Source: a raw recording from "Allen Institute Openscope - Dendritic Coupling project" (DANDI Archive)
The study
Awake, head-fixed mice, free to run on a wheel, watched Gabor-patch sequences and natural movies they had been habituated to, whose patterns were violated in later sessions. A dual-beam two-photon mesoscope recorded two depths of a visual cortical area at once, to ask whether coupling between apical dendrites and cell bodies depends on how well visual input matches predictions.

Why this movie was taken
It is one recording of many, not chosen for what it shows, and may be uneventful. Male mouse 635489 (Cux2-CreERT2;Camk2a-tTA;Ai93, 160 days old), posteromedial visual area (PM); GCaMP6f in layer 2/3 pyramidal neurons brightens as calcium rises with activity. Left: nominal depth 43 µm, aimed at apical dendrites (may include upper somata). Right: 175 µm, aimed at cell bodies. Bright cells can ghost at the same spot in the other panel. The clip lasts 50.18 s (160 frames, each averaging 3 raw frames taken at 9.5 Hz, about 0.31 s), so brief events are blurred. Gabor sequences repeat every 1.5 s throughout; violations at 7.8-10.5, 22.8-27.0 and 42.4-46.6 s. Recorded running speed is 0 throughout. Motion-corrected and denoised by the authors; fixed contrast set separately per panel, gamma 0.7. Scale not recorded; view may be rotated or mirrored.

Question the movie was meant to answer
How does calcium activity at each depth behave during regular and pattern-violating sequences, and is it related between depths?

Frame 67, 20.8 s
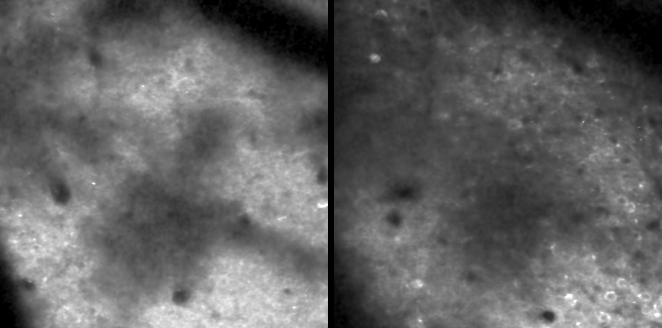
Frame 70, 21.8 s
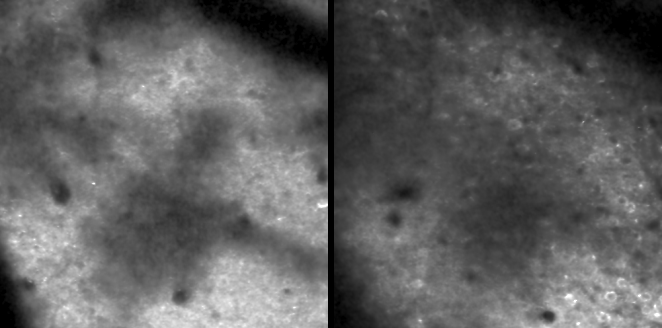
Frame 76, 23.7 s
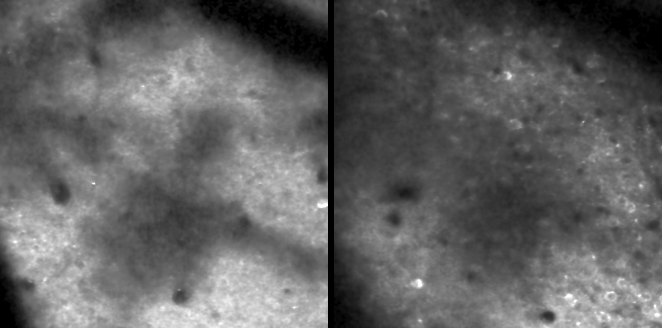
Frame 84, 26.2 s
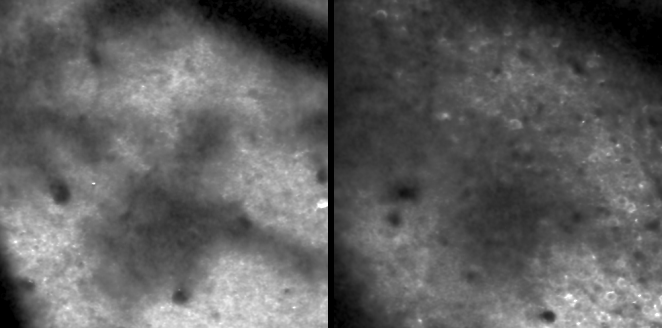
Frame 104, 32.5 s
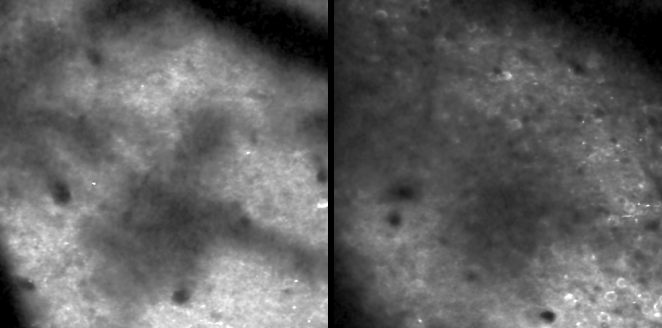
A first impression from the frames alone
The recurrent neurite appears to end at the soma that bursts near 47.7 s, yet the two are not active together. Seen: at 17.0 and 30.0 s the lower strand of the neurite runs inward and ends at almost the place where an oval ring-shaped soma is revealed at 47.0-48.6 s. That soma is not visibly bright during the 17.4 and 30.3 s neurite events. It saturates at 47.7-48.0 s, and the neurite lights up from 48.3 s, after the soma peak. Inference: the earlier notes put the parent body outside the view, but there are three options: (1) this soma's basal dendrite, with local events that do not reach the soma; (2) an axon or dendrite of another cell passing or contacting it; (3) overlap by chance. A lag of about 0.3-0.9 s is far too slow for back-propagation, which favours separate cells or separate bursts. A dendrite of this soma that flares along its length without it would be an unusual decoupling in the soma layer itself.

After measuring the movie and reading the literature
Neurite over a cell body probably another cell's
A thin nerve fibre that overlaps a cell body lit up ten times in two recordings, nine of them without any clear flash of that cell body, so it probably belongs to a different neuron and only crosses the cell in the image.

A z-stack of the junction would decide this finding and cannot be obtained here. What follows is what two-dimensional traces allow.

The question is whether a flashing neurite in the soma-depth plane belongs to the cell body it overlaps. Seen: the strand has six events in the main movie. At the first five the soma shows no clear response, at most about 6% of its later burst; the sixth falls on the decay of that burst. At 162 days the same strand fires four times, again without a somatic burst. That makes 9 of 10. In the other direction, the soma's saturated burst at 48.0 s leaves the lower strand, link and upper row at 4-8% of their usual peak, and its smaller 46.1 s event leaves the strand nearly flat. At 146 days the soma bursts, but the strand is never visible, so that movie is silent on the matter.

The strand does not end at the soma. It runs along its upper margin and hooks over its left side. Its closest partners are the upper beaded row and the link joining the two, to the right of the soma, with r 0.91-0.92, and 0.76-0.84 after removing the three largest events. Of 1,175 patches in the panel, 12 reach r 0.6, and all lie on this neurite or on one strand above it. This favours another cell's branch crossing in projection, about 85%.

Some measurements go against this or limit it. The soma interior keeps a weak correlation with the neurite (0.46, and 0.57 without the large events), which I could not explain, and it exceeds its flanks slightly at 30.3 s. Two separate strands that co-fire in 4 of 6 events did not clearly do so at 162 days, so one wide arbor with an off-frame body is only an inference. The two rows are unequal at 4.7 and 32.8 s. Cause, and axon or dendrite, are untested.

The contact itself may be made by projection within the optical section. Averaging three raw frames blurs the order at 48 s, saturation hides the true burst size, the authors' denoising may suppress weak somatic events or share signal between neighbours, and the excerpt holds one major burst. A strand peak within three frames after a random time is expected 11.5% of the time.

The nearest paper opened, PMC12121936, already treats disconnected but correlated pieces of one neuron in a plane. What remains is one ordinary example and a warning: a region drawn around the whole oval would take false events from the strand (r 0.93).

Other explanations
1. Basal dendrite of this soma with events that do not reach it (about 7%). For: overlap, the hook along the soma margin, weak residual correlation (0.46-0.57), small somatic excess at 30.3 s and at two events at 162 d. Against: a saturating burst leaves the strand at 4-8%; 9 of 10 strand events lack a burst; the link lies away from the soma.
2. Axon of another cell contacting this soma (a subset of the leading reading; about 20%). For: beaded upper row; isolated beads correlate 0.67-0.77, some peaking 1-3 frames late. Against: the lower strand is thick and continuous; perisomatic axons are mostly inhibitory (established knowledge). Untested.
3. Functional coupling from soma to the strand's cell (about 5%, also compatible with separate cells). One pairing; chance 11.5%; the 46.1 s event was not followed within 1 s.
4. Artefact of motion, focus, denoising or crosstalk (about 3%). Registration was stable, the strand recurs at 162 d, and no matching strand shows in the left correlation map.

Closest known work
Nearest opened: PMC12121936 (passages). It says axons and dendrites leave and re-enter the plane as disconnected ROIs and groups ROIs of one neuron by correlated activity. Same logic and situation; differs in tissue (CA3 axons in CA1). Its r 0.8 criterion is met by the rows, link and lower strand, but not by N (0.78) or S (0.68). Nothing is left as new beyond this one example over a soma.
- PMC9233502 (opened, passages): L2/3 tuft and basal dendrites in auditory cortex; tuft branches of one cell usually similar, with occasional single-branch events. Anaesthetised, and traced to the soma with z-stacks, which this movie lacks.
- PMC6974354 (opened, passages): high somato-dendritic coupling in L5 V1; reports debate over local events and cites L2/3 examples. Differs in layer and compartment (apical tuft).
- PMC6664352 (opened, passages): review; considerable correlation of somatic firing with basal-dendrite calcium in L5 cells.
- PMC5823956 (not opened, abstract only): contamination of somatic ROIs by surrounding structures.

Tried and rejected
- Whole-soma box: r 0.93 with the strand (frames 1-144). Rejected as soma signal because the strand overlaps the box.
- Residual soma-neurite correlation (0.46; 0.57 without the big events): I first put it down to spill from the strand; dropping the big events rules that out as sole cause. Left unexplained; haze or slow neuropil possible.
- "All branches at their floor during the burst": narrowed. N is at 6-12% and S at 24-29% (13-16 units), below the haze of about +34 beneath the soma.
- "Whole arbor confirmed on another day": dropped.
- 146 d as evidence of a silent strand: dropped, the strand is never visible there.
- First rise at 48.3 s far from the soma: weak. Mid upper beads 0.37, but outer upper row 0.12 and lower strand 0.13.
- Branch imbalance: upper exceeds lower at 4.7 s (293 against 133), and lower exceeds upper-mid at 32.8 s (221 against 38, a check, on a falling baseline). It counts against a single unit; not pursued.
- Apical dendrite in the left panel: only a faint spot at the soma's place, consistent with crosstalk.

